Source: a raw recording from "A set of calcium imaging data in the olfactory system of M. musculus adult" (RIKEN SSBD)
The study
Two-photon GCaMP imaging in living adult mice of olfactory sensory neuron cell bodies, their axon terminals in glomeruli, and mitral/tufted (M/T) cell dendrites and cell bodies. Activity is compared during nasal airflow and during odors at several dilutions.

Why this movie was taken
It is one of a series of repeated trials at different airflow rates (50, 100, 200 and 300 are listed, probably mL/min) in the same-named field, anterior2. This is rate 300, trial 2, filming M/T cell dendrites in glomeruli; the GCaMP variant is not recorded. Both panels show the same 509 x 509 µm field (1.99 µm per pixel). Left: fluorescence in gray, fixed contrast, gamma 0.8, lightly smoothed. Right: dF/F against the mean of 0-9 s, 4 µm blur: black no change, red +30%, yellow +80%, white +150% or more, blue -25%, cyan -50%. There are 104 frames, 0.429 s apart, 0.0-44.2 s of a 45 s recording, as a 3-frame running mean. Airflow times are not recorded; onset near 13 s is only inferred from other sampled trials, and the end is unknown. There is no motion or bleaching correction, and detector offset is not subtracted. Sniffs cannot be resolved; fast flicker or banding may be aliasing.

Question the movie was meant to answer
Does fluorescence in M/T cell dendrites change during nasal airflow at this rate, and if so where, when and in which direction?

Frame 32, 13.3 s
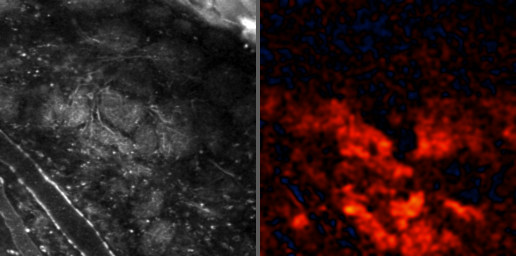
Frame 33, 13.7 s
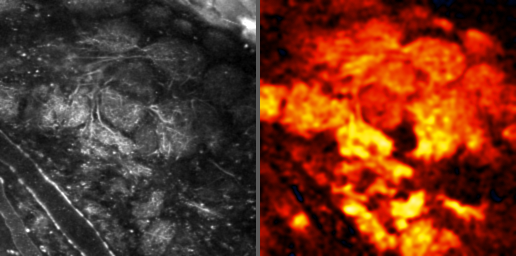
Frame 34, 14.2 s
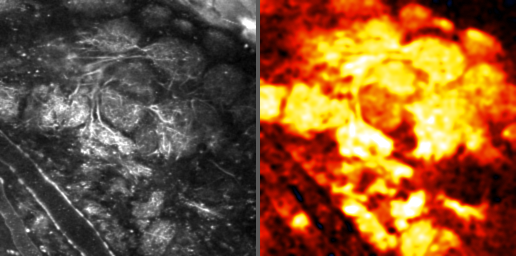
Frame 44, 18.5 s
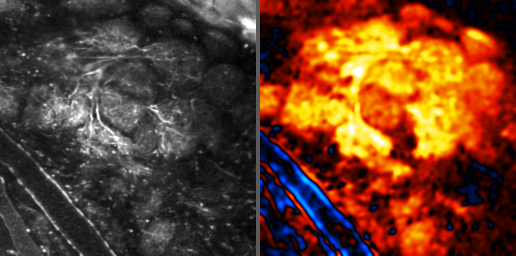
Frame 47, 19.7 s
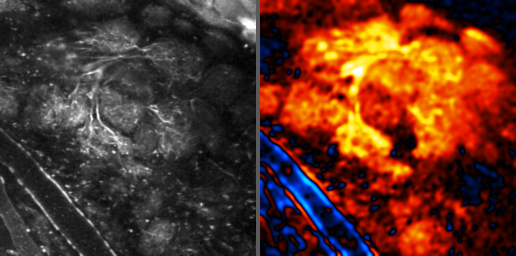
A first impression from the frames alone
A weak onset responder stays active after the shared drive collapses, then grows to a second peak. Seen: this glomerulus reaches only about 75% at the peak, when neighbours reach 130-140%. It is near 40% at 23.6 s and about 25% at 25.7 s while neighbours return to rest, then climbs to nearly 40% at 28.8 s before falling. The signal stops at the glomerular border and keeps a mottled texture. Indicator decay cannot give a renewed rise, and the large vessel has regained its resting width by then. Earlier notes report the same persistence in both other trials at this rate and much less at lower rates. Inference: tufts held down by lateral inhibition during airflow may be released afterwards, or the receptor input may be an offset, slow or residual-odor response. The rise starting near 21 s, before the collapse, suggests it is not purely an offset response.

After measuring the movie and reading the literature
One smell-map unit stays active after airflow stops
After what is probably the end of air blown through a mouse's nose, 30 of 32 sampled spots in the imaged olfactory bulb went quiet, but one large glomerulus stayed active for about ten more seconds and brightened slightly again, in three of three repeats and more weakly at lower airflow.

What cannot be tested comes first: sensory terminals, inhibition, filtered air, breathing and the stimulus clock are all absent, so cause is open. One test of release from inhibition could be made and went against it, in one weak trial.

What is seen is solid. Nearly every glomerulus brightens near 13 s and goes quiet near 24 s. The large central glomerulus does not. It holds 0.44-0.45 dF/F at 26-31 s in 3 of 3 rate-300 trials, with neighbours at zero, and half-decays at 32.6-33.9 s. Of 32 responsive spots sampled, 30 lack it; the other exception is a dim spot at upper right whose values are inflated by a near-zero baseline. Two bright bodies beside the glomerulus are also late.

The second rise is real but small. With times fixed from other trials it is 0.14-0.18 at rate 300 and 0.10 at rate 200; with fixed windows it is 0.05-0.10 and 0.11. The claimed start near 21 s fails in both other trials. The after-signal is 0.19 at rate 200 and marginal, about 0.05-0.06, at 100 and 50.

Averaging over three frames cannot make ten seconds of signal. Surround subtraction, a sharp border and fast neighbour decay argue against neuropil, blur and indicator kinetics. A vessel change accompanies these trials and axial shift was not measured.

Onset is weak, and weaker than it looks: dark gaps nearby rise about half as much as the core, so scattered light may supply half of it. This also undermines my reading that late-bright and late-dim pixels share an equal onset, though their late signals differ about 2.3-fold in held-out trials. A within-glomerulus split is only suggested.

Input outlasting the flow, mechanosensory or residual odour, is favoured at about 45%. Release from lateral inhibition fits the scaling across rates but at rate 50 neighbours are silent by 16.7 s while the core is flat until about 22 s. An OFF response fits the re-rise, but the rate-50 bump begins before the expected end of flow.

The nearest paper opened, PMC3578271, reports rare OFF glomerular regions to odour; PMC8059884 reports outlasting glutamate input for odours. New is the case with nominally odourless airflow, in M/T dendrites. It concerns one glomerulus, in one field. The likely source paper could not be read and may show it.

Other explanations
1. Release from lateral inhibition (about 22%, inferred). For: late size follows neighbour plateau across 300, 200, 100 (1.1, 0.72, 0.22 v 0.44, 0.19, 0.07); onset is weak. Against: flow and neighbour drive are confounded; at rate 50 neighbours are below 10% of peak by 16.7 s but the core is flat (0.004) at 18.5-21.5 s, and a bump comes only from about 22 s. That test is 1 of 1 trial, weak, and only sees neighbours in this plane.

2. OFF response to airflow end or resumed breathing (about 20%). For: re-rise after the collapse in 4 of 4 trials at 300 and 200; small late bumps at 100 and 50. Against: at 300 the signal never reaches baseline at the collapse; the rate-50 bump (0.11 at 22-23.7 s) precedes the 24 s collapse seen at other rates. Airflow end time is not recorded.

3. Spill or dendrites from the two bright bodies (about 8%). For: adjacent; core v body A r 0.66-0.76 at rate 300. Against: r 0.18 at rate 200; at rate 50 body A peaks near 20 s while the core is at zero; the late map has a gap between them.

4. Imaging or display artefact (about 3%). Against: ring subtraction, sharp border, flat neighbours, repeated pattern (r 0.86-0.91). For: a large vessel change in the same trials; fine detail in one unresponsive area changed by +0.6%, +0.3%, -3.5% at 27-31 s, and axial shift was not directly measured.

Other or mixed: about 2%.

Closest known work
Nearest opened: PMC3578271 (passages). OFF responses to odour end in mouse juxtaglomerular cells (3% of responding) and glomerular regions (2% of 91). Same: rare glomerulus-level activity after stimulus end. Differs: odour, different labelled cells, OFF type rather than onset plus plateau plus after-signal. Left as new: an after-signal in M/T dendrites with nominally odourless airflow, larger at higher flow.

PMC8059884 (opened): glutamate input on M/T dendrites with prolonged decays after odour offset and slow rises, differing by glomerulus. Differs: odour, 2-4 s stimuli, no re-rise in the parts read.

PMC12506969 (passages): airflow-rate-dependent calcium in GAD65 interneurons; different cells. PMC13116878 (passages): glomerulus-specific basal activity partly driven by airflow; nothing on offset found. PMC11908152, PMC3027679, PMC5890244: passages searched, no matching result.

Not readable: PMC3761593 and PMC6596515, Matsumoto 2009, Iwata 2017.

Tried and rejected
Duplicate frames or trials: none. In-plane drift: at most 0.4 px. Slow indicator decay: a neighbour falls to about 41% in one frame and 12-20% in three. Rise from 21 s: not repeated. Late signal as neuropil: survives ring subtraction.

Averaging and display: the 3-frame running mean (about 1.3 s) blurs edges by a frame and cannot make a 10 s signal; 4 um blur and the colour map do not apply to grey-panel traces; light smoothing widens the border by pixels only; 8-bit, gamma and fixed contrast alter absolute dF/F, not order or timing; single optical plane leaves axial mixing possible.

Weakened: my earlier claim that late-bright and late-dim pixels have equal onset. In depth-matched pixels (at least 8 px from the edge, chosen on 300_3) onset is 0.81 v 0.70 in 300_2, 0.73 v 0.69 in 300_4, 0.92 v 0.70 at rate 100; late is 0.65 v 0.27 and 0.65 v 0.28, a 2.3-2.4-fold difference. Dark gaps around the glomerulus rise 24-25 units at onset against 47.5 in the core, so about half the onset may be out-of-focus light.

Low rates: the late change ranks at the 98th percentile of 361 grid points at rate 50, only the 84th at rate 100.

